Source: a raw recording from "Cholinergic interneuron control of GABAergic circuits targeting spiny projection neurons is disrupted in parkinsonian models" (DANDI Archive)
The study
Cholinergic interneurons release acetylcholine in the striatum, where it acts on GABAergic interneurons that regulate spiny projection neurons. The authors compare this circuit in control mice and mouse models of Parkinson's disease.

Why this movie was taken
It is one of many repeated trials, collected to compare electrically evoked acetylcholine release between control and model mice, and was not chosen for what it shows. It is from a Parkinson's model mouse (male C57BL/6, keyword "dopamine depletion"; mouse 2, slice 1, field 1, trial 1). A live 280 µm sagittal slice is imaged by two-photon microscopy. GRAB-ACh3.0, a membrane sensor, brightens when it binds extracellular acetylcholine. Left: fluorescence, fixed contrast. Right: dF/F against the 3 s before the pulse, black -20% to white +150%. The field is a disc 50 µm across (0.13 µm raw pixels, enlarged 3x); the black corners and central dot are unscanned. The clip has 228 frames, about 51 ms apart, from 0 to 11.66 s. One electrical pulse, from a bipolar electrode outside the field, is logged at 4.95 s. Frames are smoothed in time (1-2-1 over 3 frames) and space; fine flicker is photon noise. Motion and bleaching are uncorrected. Any drug condition for this trial is not given here.

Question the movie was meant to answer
Does the acetylcholine sensor signal change around a single electrical pulse in this slice, and if so when, where, by how much and for how long?

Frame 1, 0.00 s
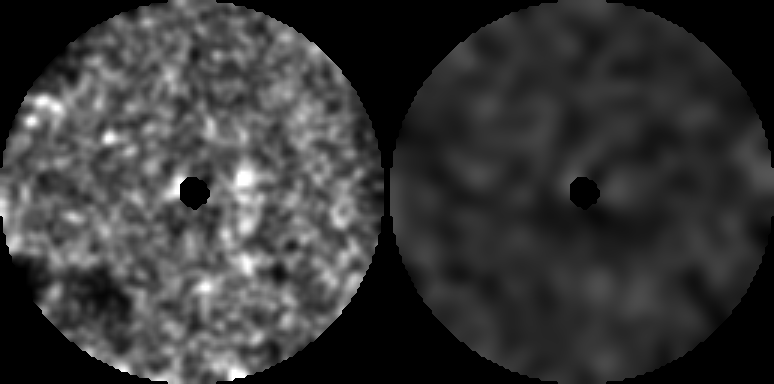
The striatal neuropil in this slice is at rest, about 5 s before the pulse. Cholinergic interneurons are only a percent or two of striatal neurons, but each spreads a dense, varicose axon through the tissue. In other slice work they fire spontaneously, so some acetylcholine is probably already present; acetylcholinesterase and diffusion keep it low, and muscarinic autoreceptors restrain further release. Released acetylcholine reaches nicotinic receptors on GABAergic interneurons and dopamine axons, and muscarinic receptors on spiny projection neurons. Dopamine normally restrains acetylcholine release through D2 receptors (PMC7547109), a brake that should be weakened in this dopamine-depleted model.

GRAB-ACh3.0, built on a muscarinic receptor, reports acetylcholine reaching the membranes that carry it, not the firing of any one cell. Those membranes form a fine, granular mesh, probably packed dendrites, axons and spines, with a few brighter clumps where sensor or membrane is concentrated. The dim patch at the lower left edge is probably a cell body or vessel that lacks the sensor. The dF/F map starts about 9% above its pre-pulse reference across the whole field. Other slices in this set, control mice included, also start high, so early bleaching under the laser is likelier than a raised acetylcholine level. Its weak mottling could be photon noise, and no local release site stands out. The pulse will test how much acetylcholine these axons release when driven together, and how long it lingers.

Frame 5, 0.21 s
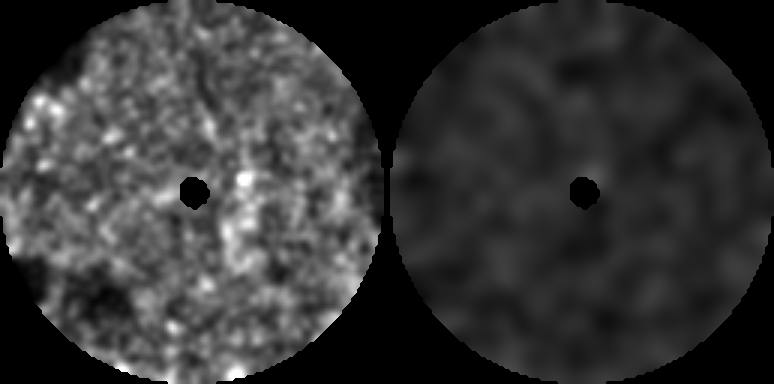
The resting neuropil shows no release event across these 0.2 s. The dF/F map lies about 7 to 9% above its pre-pulse reference and sinks slightly everywhere at once, which fits early bleaching better than a fall in acetylcholine. Its faint mottling rearranges from frame to frame instead of staying in place. Published off times for GRAB-ACh3.0 are about 0.9 to 3.7 s (PMC9363114), and evoked signals in other slices of this set last several hundred milliseconds, so a real puff should have lingered over several of these frames. That strengthens the photon-noise reading.

The elongated group of bright clumps beside the centre persists while its fine outline flickers, so it probably marks dense sensor-bearing membrane or autofluorescent material, not a site of active release. The dim patch at the lower left edge also stays put. Cholinergic interneurons may still be firing: in other slices they do so at a few spikes per second, largely out of step, and such scattered release could merge into the baseline against which dF/F is measured.

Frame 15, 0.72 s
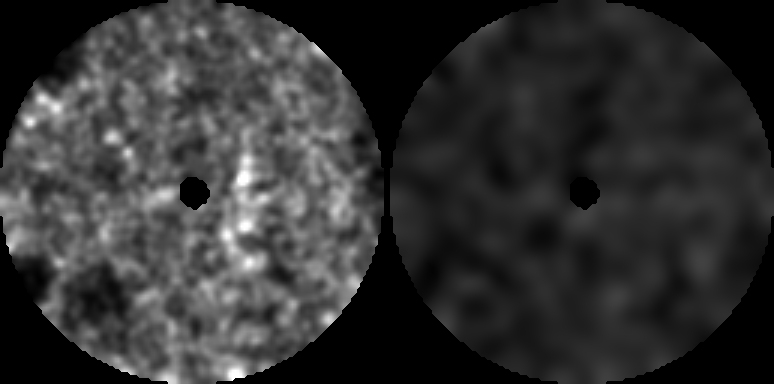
The resting neuropil shows no release event over this half second. Small lighter patches in the dF/F map fade or shift within a frame or two, too briefly to be a convincing acetylcholine transient given the sensor's slow unbinding. Beneath them the whole field sinks from about 7% to 3% above its pre-pulse reference, a drift that slows as it goes. Recordings from control mice start with the same kind of fall, so it is probably early bleaching under the laser, although this movie alone cannot exclude a small fall in acetylcholine tone. Sensor brightness has therefore not yet reached its pre-pulse level. Small or scattered release could still hide in the noise.

The bright clumps beside the centre keep their order as a winding, beaded chain about 15 µm long while their relative brightness flickers. They may belong to one sensor-rich process, perhaps a dendrite, although neighbouring membranes lying close together could look the same. Nothing suggests that this chain is sensing more acetylcholine than the tissue around it.

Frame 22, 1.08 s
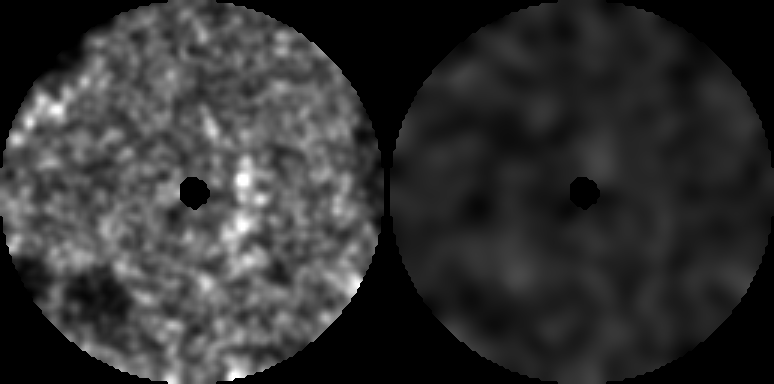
The neuropil's acetylcholine level stays at rest through this third of a second, with no release event that rises above noise. A weak lighter patch in the dF/F map beside the unscanned centre lasts a few frames and then fades, while others come and go elsewhere. Because each frame is averaged with its neighbours, photon noise alone can persist that long. A faint short streak just above the centre, near the bright chain, becomes clearer toward the end, but is no stronger than the flicker around it, so it is more likely a thin sensor-bearing process emerging from noise than a local puff of acetylcholine.

The quiet does not show that cholinergic axons are silent. A single varicosity's release may be cleared by acetylcholinesterase before it reaches enough sensor to register here.

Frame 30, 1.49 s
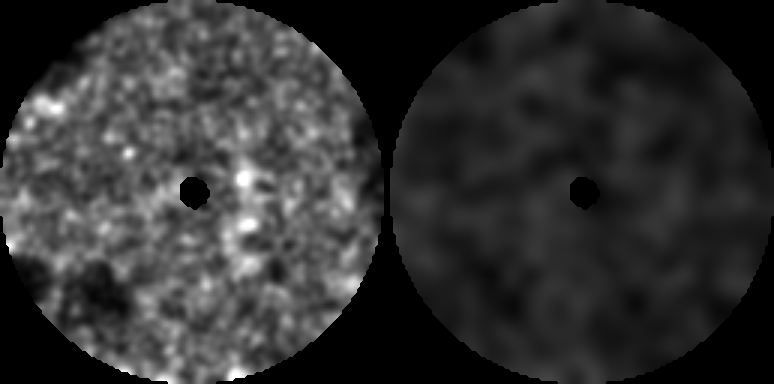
The neuropil shows no release event over these 0.4 s: the dF/F map is steady, about 3% above its pre-pulse reference, and its faint mottling keeps rearranging. A spot a micrometre or two across, up and to the left of the unscanned centre, sharpens over the last few frames, but the dF/F map shows no matching rise. Averaged over time it has stood in this place since the start, so it is a small fixed piece of sensor-bearing membrane seen through flicker. The short streak above the centre looks fainter from about 1.2 s in single frames, yet in the average it too has kept its place and contrast since the start. That supports a thin, fixed process there and makes noise alone unlikely.

The dim region at the lower left now reads as two unlabelled profiles separated by a thin, brighter band. Neighbouring cell bodies with sensor-bearing neuropil between them would look like this, because a membrane sensor leaves cell interiors dark, but a vessel remains possible.

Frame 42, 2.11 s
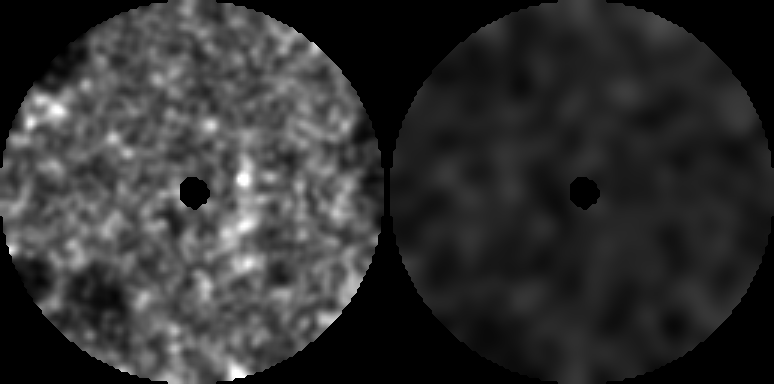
The neuropil shows no release event across these 0.6 s as the recording enters the 3 s baseline window at about 1.95 s. The dF/F map sinks gently from about 3% to 2% above its reference, the slow end of the early decline and probably still bleaching. There is no step, so the baseline does not start on the tail of a distinct acetylcholine transient, but its first part is slightly brighter than its last. A later evoked rise will therefore look a percent or two smaller than it is.

The small spot up and to the left of the centre fades and returns in nearly the same place, without a lasting dF/F rise. That favours a fixed bit of sensor-bearing membrane over pure flicker, and still gives no sign of release. The bright chain keeps its bend and its beads, and a dark gap 2 to 3 µm wide persists beside its lower end. The gap is probably a profile without sensor, such as the inside of a thick process or an unlabelled axon bundle, though its identity cannot be settled here.

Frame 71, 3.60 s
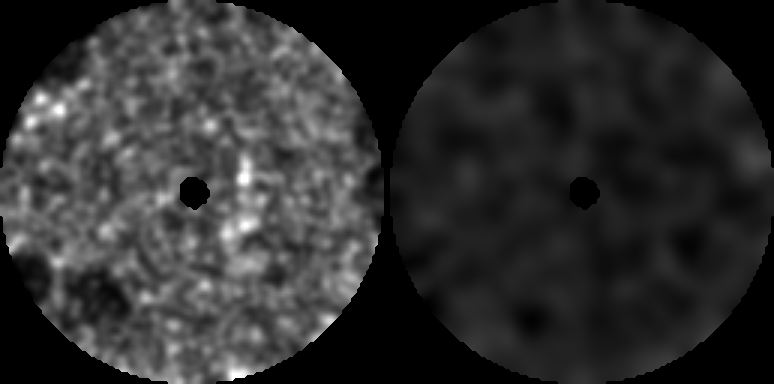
The neuropil shows no release event for another 1.5 s. This stretch lies inside the baseline window, so the dF/F map must average near zero over that window as a whole. Within this part it slips from about +2% to 0%, a slow, field-wide decline that fits continued bleaching, with no lasting local rise. The evoked response will thus be measured against a reference that drifts by a few percent at most. A coordinated burst of spontaneous release by many cholinergic axons should have brightened the field for several frames, and none appears, though asynchronous release could continue unseen.

A small patch beside the unscanned centre, on the side away from the bright chain, is strongest at about 2.6 s, with at most a faint dF/F counterpart, then weakens and recurs in nearly the same place. A fixed piece of sensor-bearing membrane seen through photon noise explains this better than repeated acetylcholine puffs. The chain and the dark gap by its lower end stay in place, so tissue drift is minimal.

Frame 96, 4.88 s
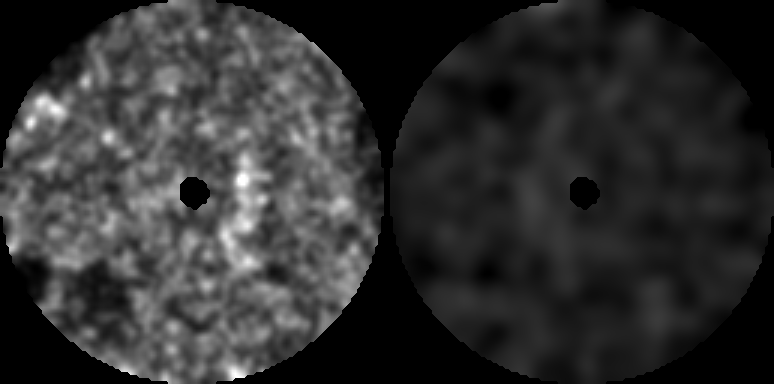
The neuropil reaches the pulse at rest: until 4.83 s acetylcholine shows no release event or lasting rise, and the dF/F map has slipped to about 2% below its reference with the slow drift. At 4.88 s a weak lighter band appears in the neuropil around the unscanned centre, mainly on the side away from the bright chain. It averages about 8% in a ring 5 to 9 µm out, above the usual noise, while the outer rim stays at baseline. This frame is averaged with the next, whose scan runs past the pulse at 4.95 s, so the band is probably the first evoked light and not release before the pulse.

A thin, curved line runs into the unscanned centre at 4.47 s, where the recurring patch lay, and fainter traces appear there before and after. The patch may therefore be part of a fine sensor-bearing process. The short streak above the centre also recurs in about the same place, which makes fixed membrane likely. Neither structure has a lasting dF/F rise, so both probably show where sensor sits, not where acetylcholine is released.

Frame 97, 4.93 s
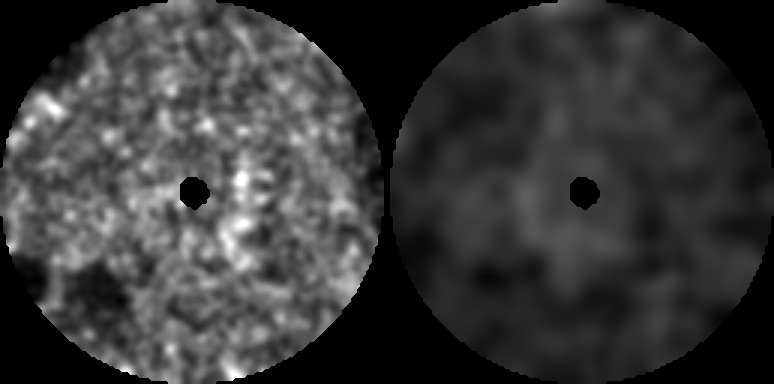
The neuropil shows the first trace of evoked acetylcholine release. The dF/F map lifts broadly, to about 21% in the neuropil within 9 µm of the unscanned centre but only about 4% at the outer rim. Unlike earlier mottling, the lift spans much of the inner field at once, as expected if the pulse drives many cholinergic varicosities together.

The frame's label precedes the pulse at 4.95 s, but its scan and smoothing with the next frame bring in light from just after it. The weaker outer rim need not mean less release there or a wave spreading outward: the other recordings in this set tend to brighten from the centre in the same way, control mice included, so the centre is probably scanned later in each frame. The bright chain does not lead the change, rising only about 5 to 7%. One step cannot establish release; it must persist or grow.

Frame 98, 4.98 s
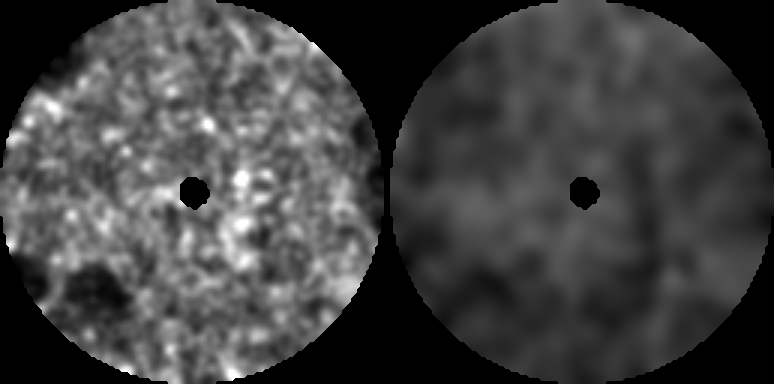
The neuropil is now releasing acetylcholine in response to the pulse: the lift at 4.93 s has persisted, strengthened and spread. The dF/F map averages about 20% over the field, from about 32% beside the unscanned centre to 16% at the rim, which lagged a frame ago. The pulse probably drives many cholinergic axons at once, and their overlapping release would give this broad rise without a point source. The centre-to-rim difference is probably scan timing, not transmitter spreading outward. The tissue also moves by about 0.2 to 0.3 µm, all parts together, starting with the pulse. Such a shift would redistribute local brightness slightly but cannot lift the whole field.

The rise is uneven. The unlabelled profile at the lower left gains almost no light, as expected where there is little sensor membrane, and this argues against stray light from the stimulus. The bright chain rises only about 8 to 12%, half the field average, whereas the dark gap beside it rises with the neuropil. The chain's brightness may therefore come partly from sensor held inside a cell or already occupied, or from autofluorescence.

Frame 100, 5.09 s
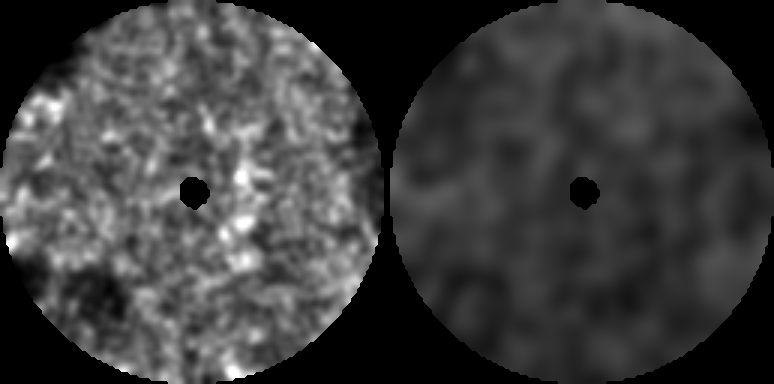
The evoked acetylcholine signal has stopped growing and is already weakening, about 0.1 s after the pulse. The dF/F map averages about 21% at 5.03 s, then 16% at 5.09 s, and the neuropil around the unscanned centre falls first, as it rose first, which fits its later place in each scan. The signal still sits above the resting level across most of the field, so some acetylcholine remains bound. Release was probably one brief, synchronous burst, with diffusion and acetylcholinesterase now removing transmitter. The fall is fast for a sensor with published off times of 0.9 to 3.7 s (PMC9363114), but other slices of this set also decay within a few hundred milliseconds, so the speed does not mark this rise as an artefact.

Outer neuropil on the side opposite the unlabelled profile responds most, averaging about 28% over these frames, against about 11% along the rim beside the profile. The uneven response probably reflects differences in sensor or in recruited axons. The bright chain stays low at 5.09 s, at roughly 7 to 10%, which strengthens the reading of unresponsive sensor or autofluorescence there. The unlabelled profile hardly responds.

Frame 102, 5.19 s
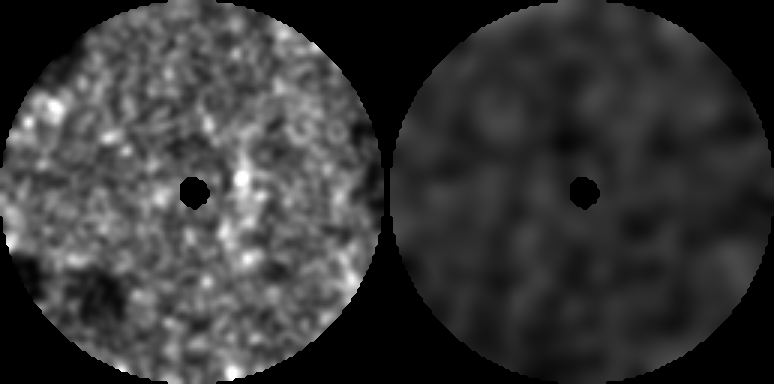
The evoked acetylcholine signal keeps draining from the neuropil and has fallen to under half its peak about a quarter of a second after the pulse. The dF/F map averages about 11% at 5.14 s and 8% at 5.19 s, with patches back at baseline, such as the one just above the unscanned centre. The decline is shared by most of the field, which fits one brief burst followed by clearance, with no sign of a second wave of release.

The fall follows a smooth decay with a time constant of about 0.15 s, as expected of transmitter leaving and not of a single-frame stimulus artefact. In a model of striatal tissue, diffusion, not acetylcholinesterase, ends the signal over the first milliseconds, and tissue-wide clearance takes hundreds of milliseconds (PMC8878708). In other slices an acetylcholinesterase-inhibiting drug lengthened GRAB-ACh3.0 signals (PMC13449880), so the visible decay probably mixes clearance by the enzyme with unbinding from the sensor. A small, rounded patch up and to the left of the centre, and another near the lower right rim, stay slightly raised over these frames. They could be spots of lingering acetylcholine, but they are close to the mottling seen at rest.

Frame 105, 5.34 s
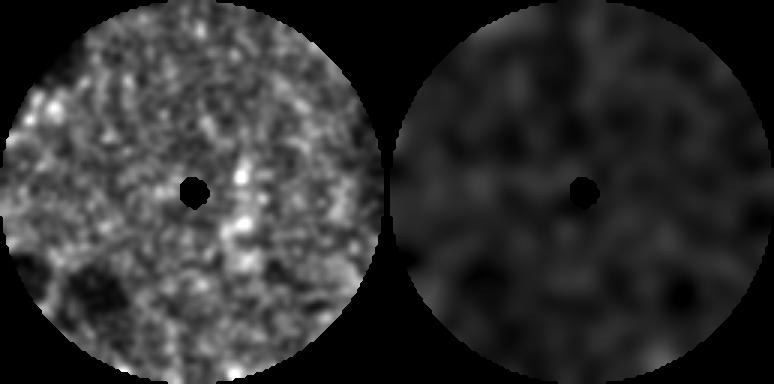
The neuropil has nearly returned to its resting acetylcholine signal about 0.4 s after the pulse. The dF/F map slips from about 8% at 5.19 s through 6% and 4% to 1% at 5.34 s, with no plateau or second rise. Because the field had drifted about 2% below its reference before the pulse, roughly an eighth of the peak still remains at 5.34 s. The two patches that might hold lingering acetylcholine, up and to the left of the centre and near the lower right rim, fade with the rest, so mottling explains them better. This is the tail of the same decay: transmitter is cleared while the last bound sensor lets go.

Dips below baseline at the unlabelled lower left profile and near the dark gap probably reflect noisy ratios where sensor is sparse, not a local loss of acetylcholine. A lower bead of the bright chain brightens without a matching dF/F rise, so flicker or a slight focus shift is likelier than release there.

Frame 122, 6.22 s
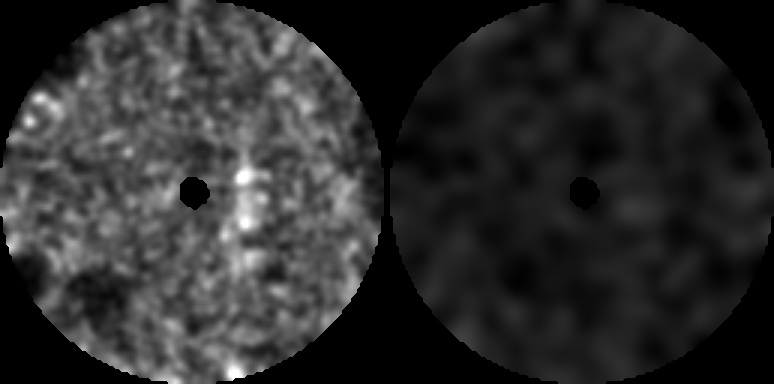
The neuropil finishes its return by about 5.4 s and then stays at its resting acetylcholine signal to 1.3 s after the pulse, so the evoked release was a single brief event. The dF/F map shows only weak patches that rearrange between frames, with no second rise or slow tail. Release from the pulse therefore does not appear to set off a later coordinated burst among the cholinergic axons.

The field slips from about -1% at 5.50 s to -2% at 5.91 s and -3% at 6.22 s. In other work, cholinergic interneurons inhibit one another through GABAergic cells strongly enough to suppress their tonic firing (PMC7547109), which could lower acetylcholine tone. Here the decline continues the slow drift already present before the pulse and matches it within about 1%, so bleaching explains it and no undershoot is established. The tissue displacement that began with the pulse is also relaxing, with roughly half of it gone by 6.2 s.

The bright chain keeps its bend, and small side beads recur next to its upper part. These are probably fixed sensor-bearing membrane, perhaps spines or neighbouring processes, since no lasting dF/F rise accompanies them.

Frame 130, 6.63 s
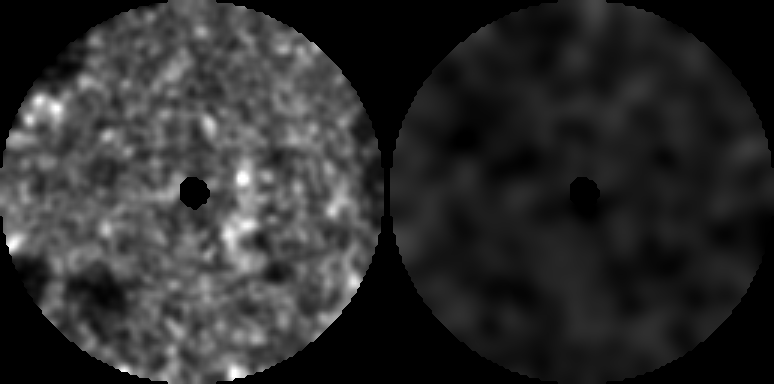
The neuropil stays at its resting acetylcholine signal through about 1.7 s after the pulse, with no delayed release. The dF/F map remains near zero; a broad, faint lighter patch toward the rim beyond the bright chain at 6.37 s largely breaks up within a frame or two, too briefly for a convincing transient. The slight darkening I raised at 6.22 s does not deepen, so a drop in acetylcholine tone from a cholinergic pause remains unsupported, although a small dip could hide in the noise.

The short streak above the centre is visible again from 6.37 s, which further favours a fixed sensor-bearing process. A small clump between the chain and the nearest rim looks more compact from about 6.4 s, and a second small dark gap opens beside the chain's lower bend by 6.57 s. Without a matching dF/F rise, photon noise or a slight focus shift explains these better than release or moving membrane.

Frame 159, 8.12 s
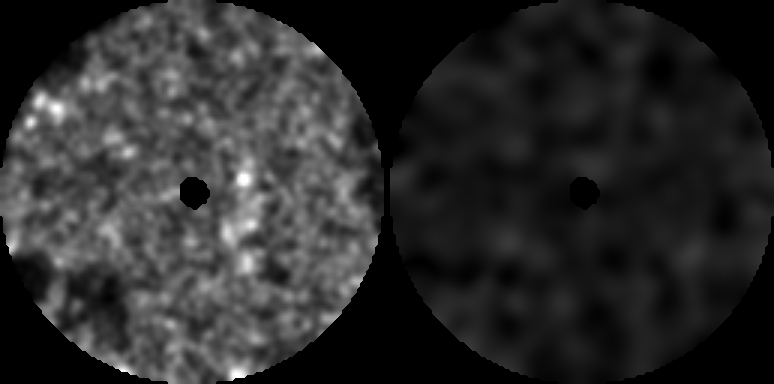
The neuropil shows no delayed or rebound release to about 3.2 s after the pulse. The dF/F map lies about 3 to 4% below its reference, a slow field-wide sag that continues the drift seen before the pulse and is probably bleaching. Its lighter and darker patches, such as the dark one beside the unscanned centre at 7.86 s, change place between the sampled frames. The return to rest is therefore stable, although it does not show that the axons could release as much again, which only a second pulse could reveal.

Two small spots up and to the left of the centre are clear from 7.60 to 8.12 s without a lasting dF/F rise, so they are probably sensor-bearing membrane. The second dark gap I noted beside the chain's lower bend is no longer distinct, which favours noise or a slight focus shift. The larger gap and the chain's bend persist.

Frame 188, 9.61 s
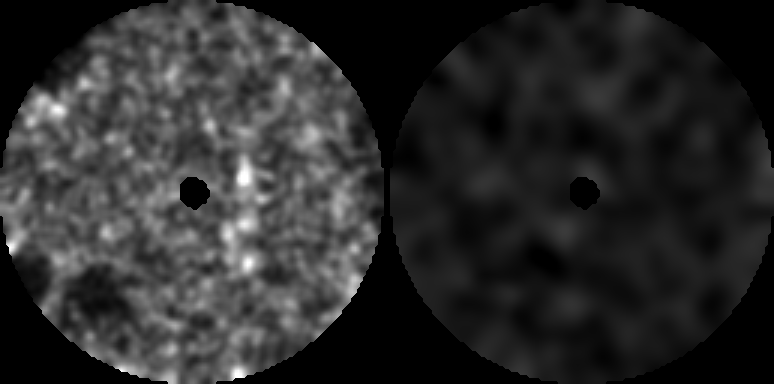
The neuropil shows no late release to about 4.7 s after the pulse. The dF/F map lies about 3 to 4% below its reference: a slight overall lightening at 8.37 s, by little more than 1%, is gone by 8.63 s, and a faint band above and beyond the bright chain at 9.35 s has largely broken up by 9.61 s. The sag is lasting and shared by the whole field. Because it began before the pulse and appears in control slices too, slow bleaching explains it better than a sustained drop in acetylcholine tone, although a small drop could hide within it.

The short streak above the centre recurs in the same place from 8.63 to 9.61 s without a matching dF/F rise, so fixed sensor-bearing membrane is now its likeliest source. The side beads by the chain's upper part return too, again fitting spines or neighbouring processes. The larger unlabelled profile at the lower left looks rounded and roughly 7 to 8 µm across, which could be a spiny projection neuron's cell body cut off-centre, or a capillary.

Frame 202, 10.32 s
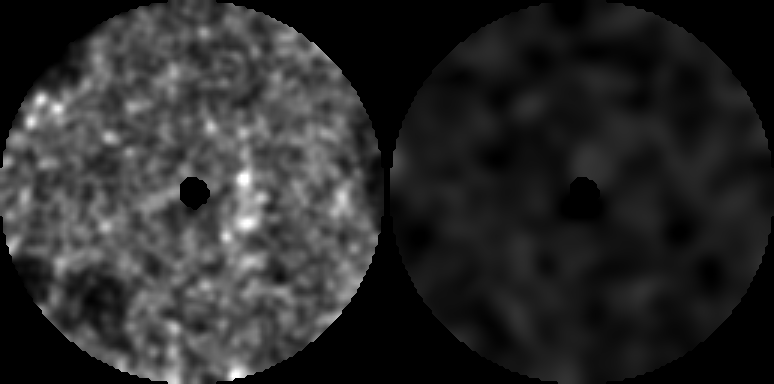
The neuropil shows no late release to about 5.4 s after the pulse. The dF/F map has sagged to about 5% below its reference, evenly and slowly as bleaching would, and its patches rearrange. A dark notch against the unscanned centre at 10.32 s is probably noise where little signal is collected, not a local fall in acetylcholine. The tissue has now been quiet for more than ten times as long as the evoked signal lasted. Any change in the ongoing release that the cholinergic axons sustain is too small to separate from the drift.

A thin line runs into the unscanned centre at 10.22 and 10.32 s, on the side away from the bright chain and close to where I saw one at 4.47 s. Its return without a dF/F rise strengthens the reading of a fine sensor-bearing process, perhaps a thin dendrite or axon. The chain's lowest bead dims while the one above it brightens; such opposite changes fit photon noise or slight focus shift better than a change in acetylcholine.

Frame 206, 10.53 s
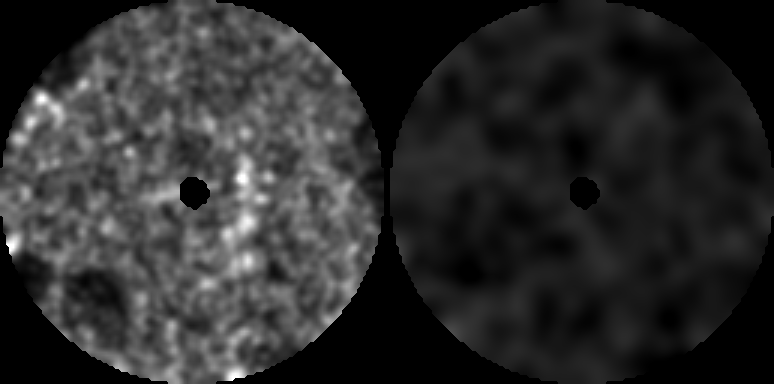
The neuropil shows no late release to about 5.6 s after the pulse. The dF/F map stays about 4% below its reference on the slow drift, and its patches rearrange between frames. The dark notch against the unscanned centre lasts to 10.43 s and is gone by 10.48 s, without any wider drop around it. That fits the noise reading I gave it, rather than a local fall in acetylcholine.

The thin line running into the centre fades at 10.43 and 10.48 s, then returns at 10.53 s at a flatter angle. Its apparent fading and turning are what photon noise does to a dim structure: averaged over these frames and over earlier stretches, it stands in the same place with similar contrast. It is therefore probably one fixed, fine sensor-bearing process. Two side beads stay beside the chain's upper part from 10.43 to 10.53 s without a dF/F rise, again fitting spines or neighbouring membrane rather than release sites.

